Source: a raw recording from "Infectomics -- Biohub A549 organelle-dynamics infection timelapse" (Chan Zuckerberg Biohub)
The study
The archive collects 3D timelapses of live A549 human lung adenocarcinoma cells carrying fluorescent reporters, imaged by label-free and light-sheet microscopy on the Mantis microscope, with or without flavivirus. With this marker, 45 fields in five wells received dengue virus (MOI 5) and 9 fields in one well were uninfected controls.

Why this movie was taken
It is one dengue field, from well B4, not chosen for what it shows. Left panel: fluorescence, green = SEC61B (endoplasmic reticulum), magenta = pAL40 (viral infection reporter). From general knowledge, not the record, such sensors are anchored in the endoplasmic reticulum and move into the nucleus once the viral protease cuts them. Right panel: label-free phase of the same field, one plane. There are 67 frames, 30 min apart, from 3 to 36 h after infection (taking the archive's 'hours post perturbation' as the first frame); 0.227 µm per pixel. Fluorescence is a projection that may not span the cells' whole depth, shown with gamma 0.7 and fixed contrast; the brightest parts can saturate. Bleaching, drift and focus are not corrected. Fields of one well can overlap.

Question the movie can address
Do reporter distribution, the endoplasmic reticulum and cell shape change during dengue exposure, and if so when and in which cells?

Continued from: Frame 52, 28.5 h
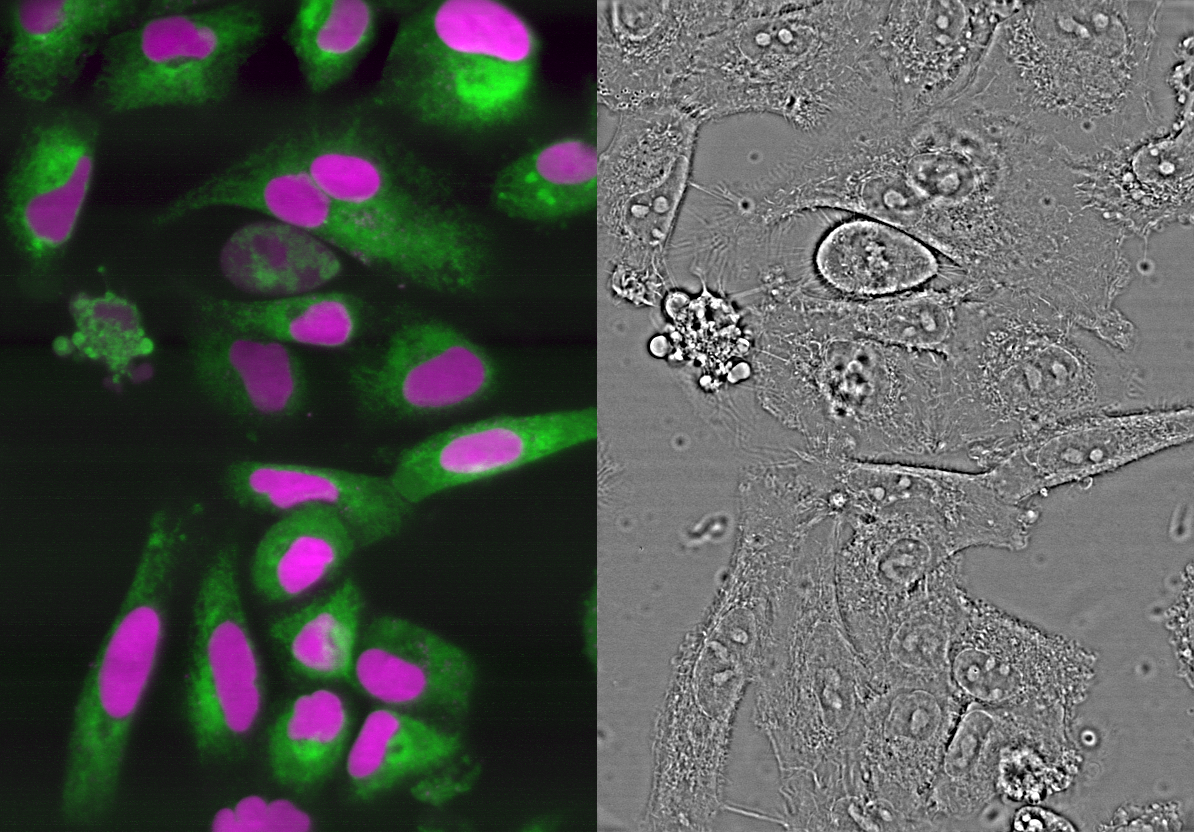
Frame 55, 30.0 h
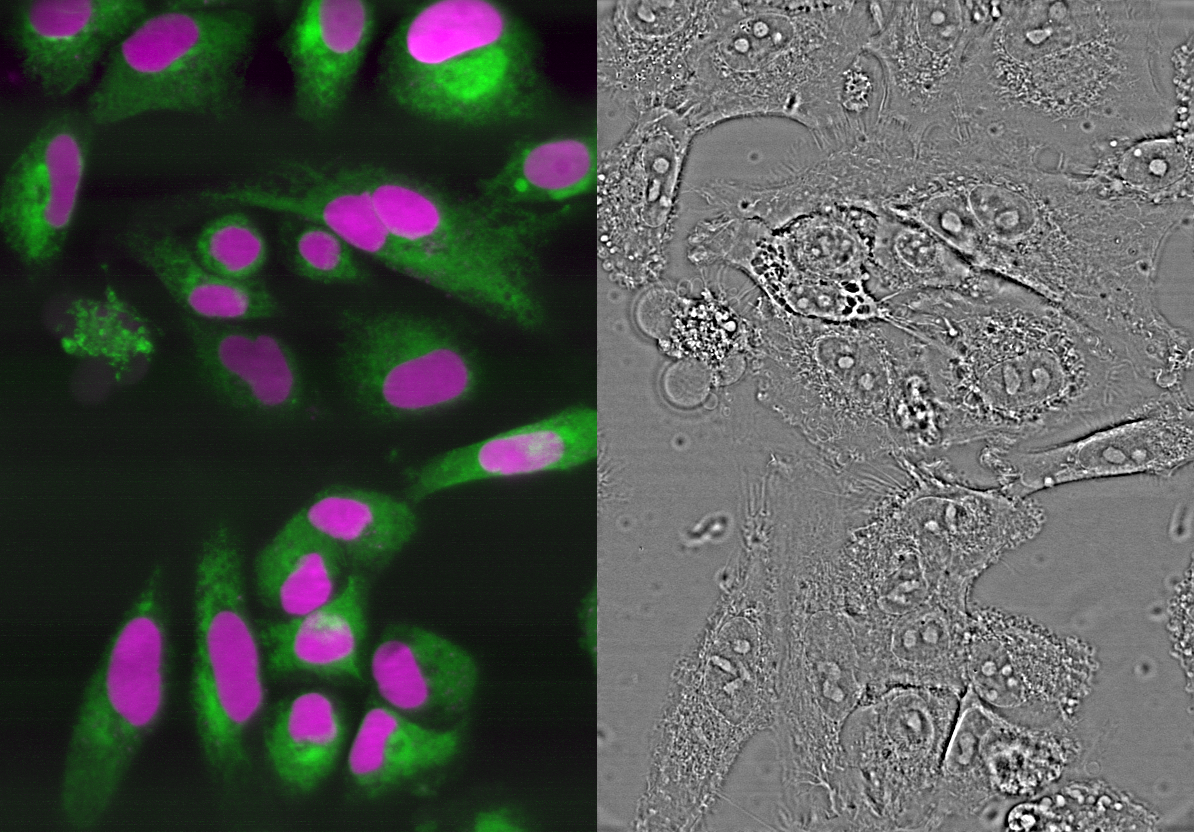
The oval cell below the binucleate one divides, and vacuoles begin to fill the cells around it. By 29.0 h it was pinching into two, with pAL40-filled blebs at its ends that carry little SEC61B, as expected if soluble reporter flows into blebs faster than endoplasmic reticulum. By 29.5 h both daughters had SEC61B-bearing cytoplasm around small, reporter-rich nuclei, again reloaded within about half an hour. Cells can therefore still complete division around 29 h, well after their reporter shifted.

The small neighbour just below these daughters shows clear vacuoles at both ends by 29.5 h and is crowded with them by 30.0 h, while a ring of small vesicles gathers around the nucleus of the large flat cell. The onset is fast and starts in adjacent cells, but dilated endoplasmic reticulum and swollen endosomes cannot yet be told apart.

The left-middle corpse lost most of its pAL40 by 29.5 h, and its blebs became large pale spheres by 30.0 h while SEC61B debris remained. That supports secondary membrane rupture, here within about two hours of collapse. The right spindle cell withdrew from its lower neighbour by 29.0 h and shows a SEC61B-rich, reporter-poor patch over its nucleus, probably membrane indenting or overlying it. The top-right cell's dense zone persists, still a remodelling candidate.

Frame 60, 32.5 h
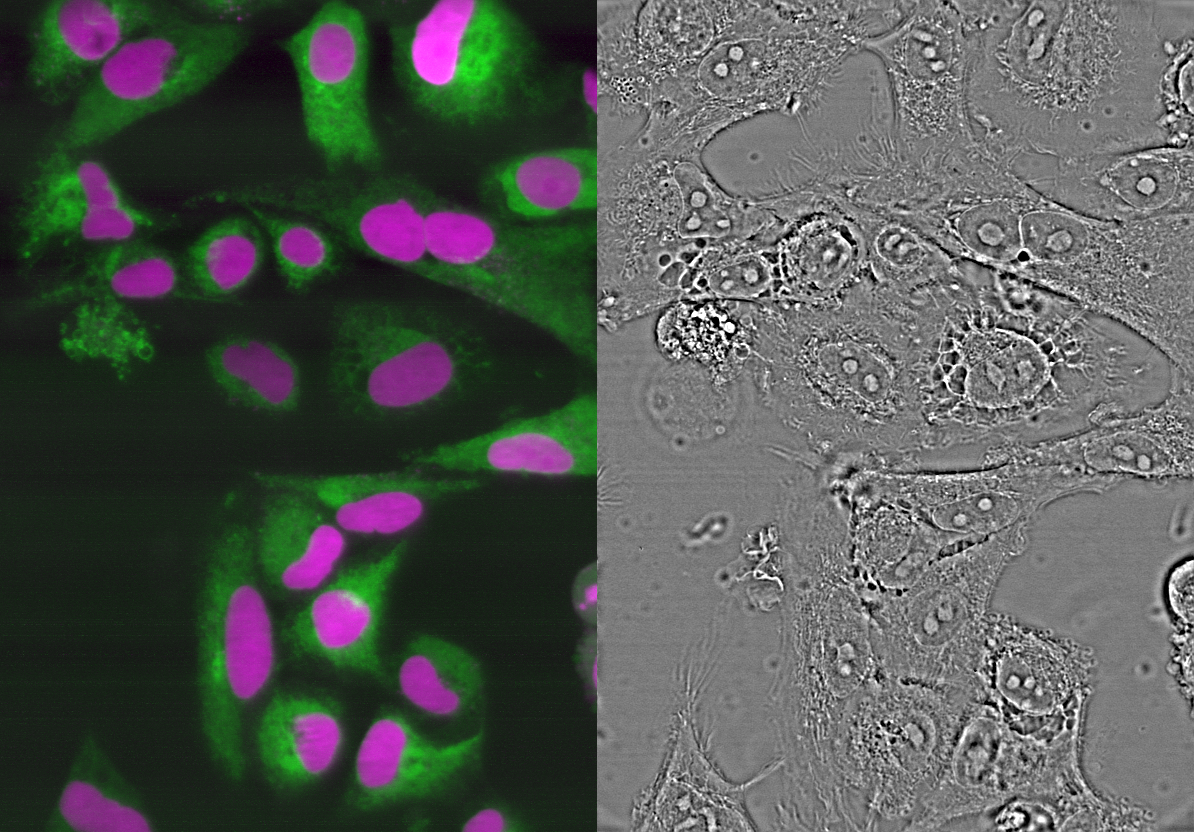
Vacuolation is now the clearest new cell change, while pAL40 remains nuclear. In the small neighbour below the youngest daughters, vacuoles fill its drawn-out left end from 30.5 h, and SEC61B forms a mesh around them. In the large flat cell the perinuclear vesicles enlarge from about 30.5 h and form a full ring by 32.5 h, as SEC61B thins into a mesh around dark gaps; the left of the two young daughters also gains vacuoles around its nucleus. Swollen endoplasmic reticulum would fit, and Zika causes ER-derived vacuoles in other cells (PMC6971992), but enlarged endosomes pushing the network aside would look similar. Smaller vacuoles also appear in a lower-right cell.

The uppermost lower-cluster cell squeezed its nucleus into a dumbbell by 31.0 h, then recovered a smooth oval by 32.5 h as it stretched sideways. Its nucleus kept pAL40, arguing for deformation without lasting rupture. The right spindle cell's SEC61B patch cleared by 30.5 h, again reversible. The top-right dense zone persists but spreads out, weakening the case for fixed remodelling.

A cell cut off by the right edge rounds from 31.0 h with pAL40 spread through it by 31.5 h. By 32.5 h two adjoining bodies are seen, each gathering reporter into compact spots, so it is probably dividing rather than dying.

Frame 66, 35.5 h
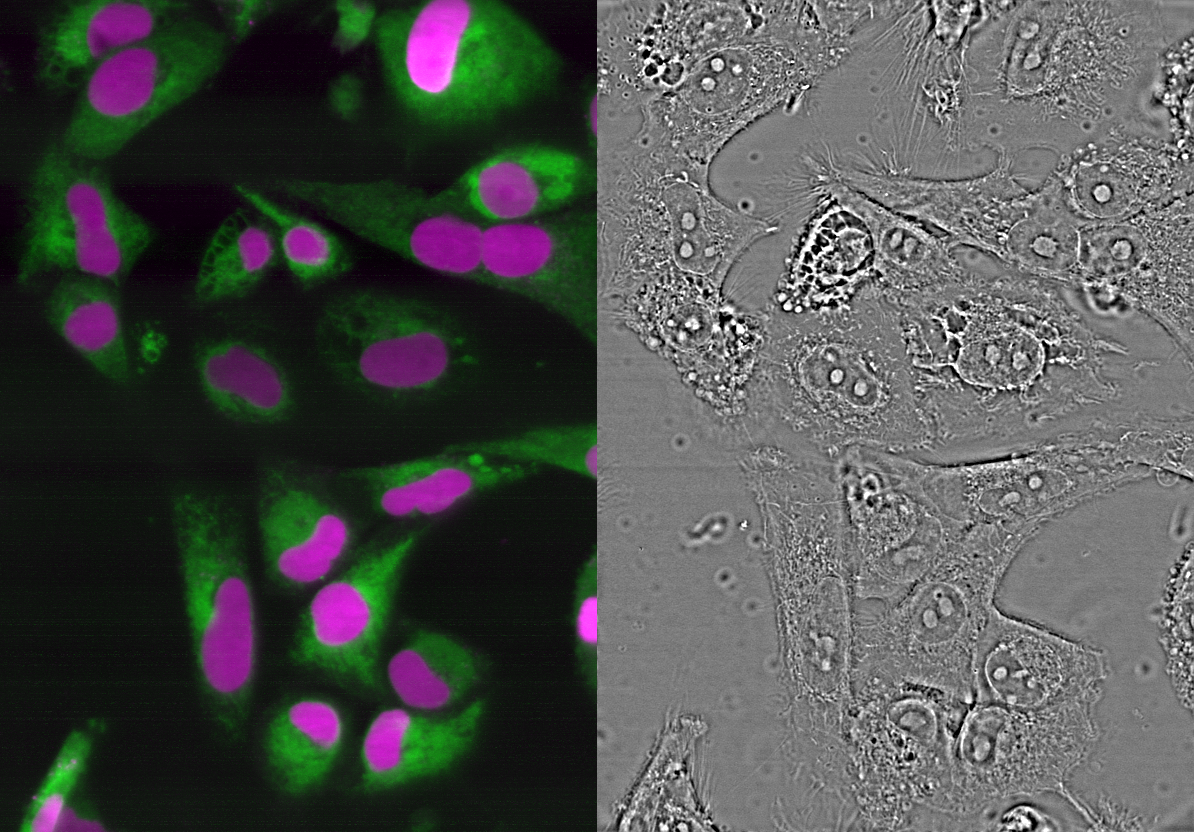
Vacuolation shifts between cells while pAL40 remains nuclear. The small cell that vacuolated first had lost its large vacuoles by 33.0 h and spread with an intact nucleus. The left of the two daughters born at 29 h instead rounds up around its vacuoles by 33.0 h, and its SEC61B opens into a mesh around dark gaps by about 33.5 to 34.0 h; by 35.5 h its cytoplasm looks foamy, and the nucleus is smaller and pushed aside, while its sister stays clear. The upper-left cell develops similar gaps by 35.0 h. Dilated endoplasmic reticulum or other swollen compartments displacing it both fit, and viral or general stress could drive either. The large flat cell keeps its vacuoles and an intact nucleus, so vacuolation does not kill quickly there, and the lower-right cell's smaller vacuoles also clear.

The top-centre cell, the upper daughter of the 20.5 h division, was spread with its nucleus visible at 35.0 h; by 35.5 h only SEC61B-bearing fragments and adhesion fibres remain in view. Abrupt death is likely, ten hours after its sister died, although part of the cell may have retracted beyond the field edge. The left-middle corpse lost most of its remaining SEC61B by 35.0 h, as a neighbour moved against it; dispersal or engulfment could explain this.

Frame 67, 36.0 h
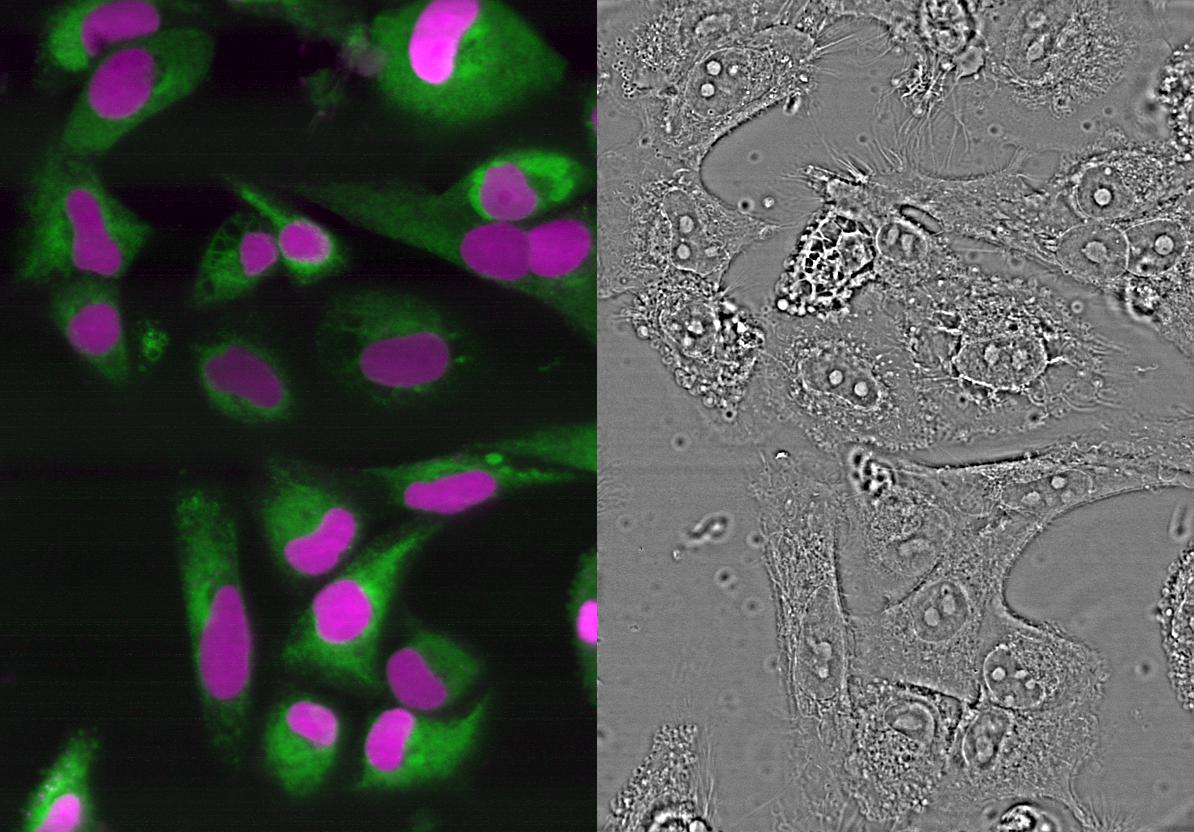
Vacuolation proves reversible again in this last half hour, while pAL40 stays nuclear in the survivors. In the upper-left cell, most large vacuoles disappear and SEC61B closes into a more even field; the large flat cell also loses its biggest gaps. Such quick recovery fits transient swelling of the endoplasmic reticulum or of neighbouring compartments better than permanent remodelling, though one label-free plane could miss vacuoles. The small foamy cell keeps its mesh and an intact nucleus.

The top-centre remains now include a granular body with faint SEC61B and diffuse pAL40 but no nucleus, favouring death with membrane rupture over simple retraction. The binucleate cell's paired nuclei shift together by roughly 10 µm, and the uppermost lower-cluster nucleus smooths again, so these cells remain mechanically active.

Over the movie, the nuclear reporter shift is the consistent change; it is absent as a population shift from uninfected fields followed to the same age, so virus exposure is its likely cause. Foamy vacuolation came later in some cells and was not seen in the uninfected fields where I looked. Death is less telling, since an occasional collapsing or blebbing cell also appears there.

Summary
Dengue is translated and replicates on the endoplasmic reticulum, marked here by SEC61B. The pAL40 reporter is probably held on that membrane until the viral protease frees it to enter the nucleus. At 3.0 h, nuclei were darker than the cytoplasm. In the earliest cell nuclear reporter climbed from the first frames and passed the cytoplasm at 6.0 to 6.5 h; the shift was widespread by 12.0 h, reached nearly every cell by 16.5 h and persisted to 36.0 h. A similar dengue sensor began to shift at about 8 h in other cells (PMC9640912). Shifted cells still divided, including around 16.0, 20.5, 29.0 and probably 32.5 h. Reporter spread through mitotic cells and returned to daughter nuclei within about half an hour, as a soluble, imported protein would. Scattered cells collapsed into blebs, which looked apoptotic, around 13.0, 24.0, 25.5 and 28.0 h, and another probably died by 35.5 h; several corpses lost soluble reporter before SEC61B, suggesting secondary membrane rupture. SEC61B-dense zones came and went, sometimes with ordinary division. Multiple vacuoles opened the network into a mesh in some cells from about 29.5 h, partly reversibly.

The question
Yes for the reporter, partly for the rest. Reporter distribution clearly changes: compare 3.0 h with 14.5 and 21.0 h. Timing differs between cells, and the last holdout's daughters show it only by 16.5 h. In four uninfected fields, nuclei generally stayed darker than the cytoplasm to 36 h, while a dengue field from another well shifted over the same hours as this one, so basal release or imaging does not explain it. The endoplasmic reticulum changes less consistently: dense zones are ambiguous, while coarse patches at 28.5 h and the foamy cell at 36.0 h are clearer but confined to a few cells. No such foamy cells were seen in the uninfected frames examined, and one appears late in the other dengue field, so a link to infection is plausible. Shape changes include migration, mitotic rounding, reversible blebbing and death (14.5, 28.5 h). Uninfected fields grew almost confluent, whereas both dengue fields kept open gaps, but blebbing and occasional collapse occur in the uninfected fields too. The controls come from one well, and no independent viral marker is shown.

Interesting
1. Cells keep dividing after the shift: the first cell to shift divided some ten hours later. Protease activity, if that is what the shift reports, does not rapidly arrest the cycle. The divisions are clear; infection of each cell is inferred. Track lineages in infected and control fields, then stain for NS3 or double-stranded RNA.

2. In the binucleate cell, first the upper nucleus (21.5 h) and then the lower (24.0 h) dimmed in reporter and recovered. Each time SEC61B over that nucleus rose several-fold and the cytoplasm gained no reporter. Endoplasmic reticulum lying over or pressed into a thinned nucleus is therefore likelier than envelope rupture; I am fairly confident of the pairing, less of the geometry. Full-depth stacks with a second nuclear protein and a rupture marker such as cGAS or BAF would decide.

3. Vacuolation differs between neighbours and even sisters: the first cell affected had cleared by 33.0 h, the large flat and upper-left cells partly by 36.0 h, while one daughter of the 29 h division stayed foamy and its sister stayed clear. This may reflect reversible swelling of the endoplasmic reticulum, or endosomes displacing it. I am confident of the vacuoles, not their identity. Add luminal and endosomal markers, electron microscopy, and a dengue replication inhibitor.

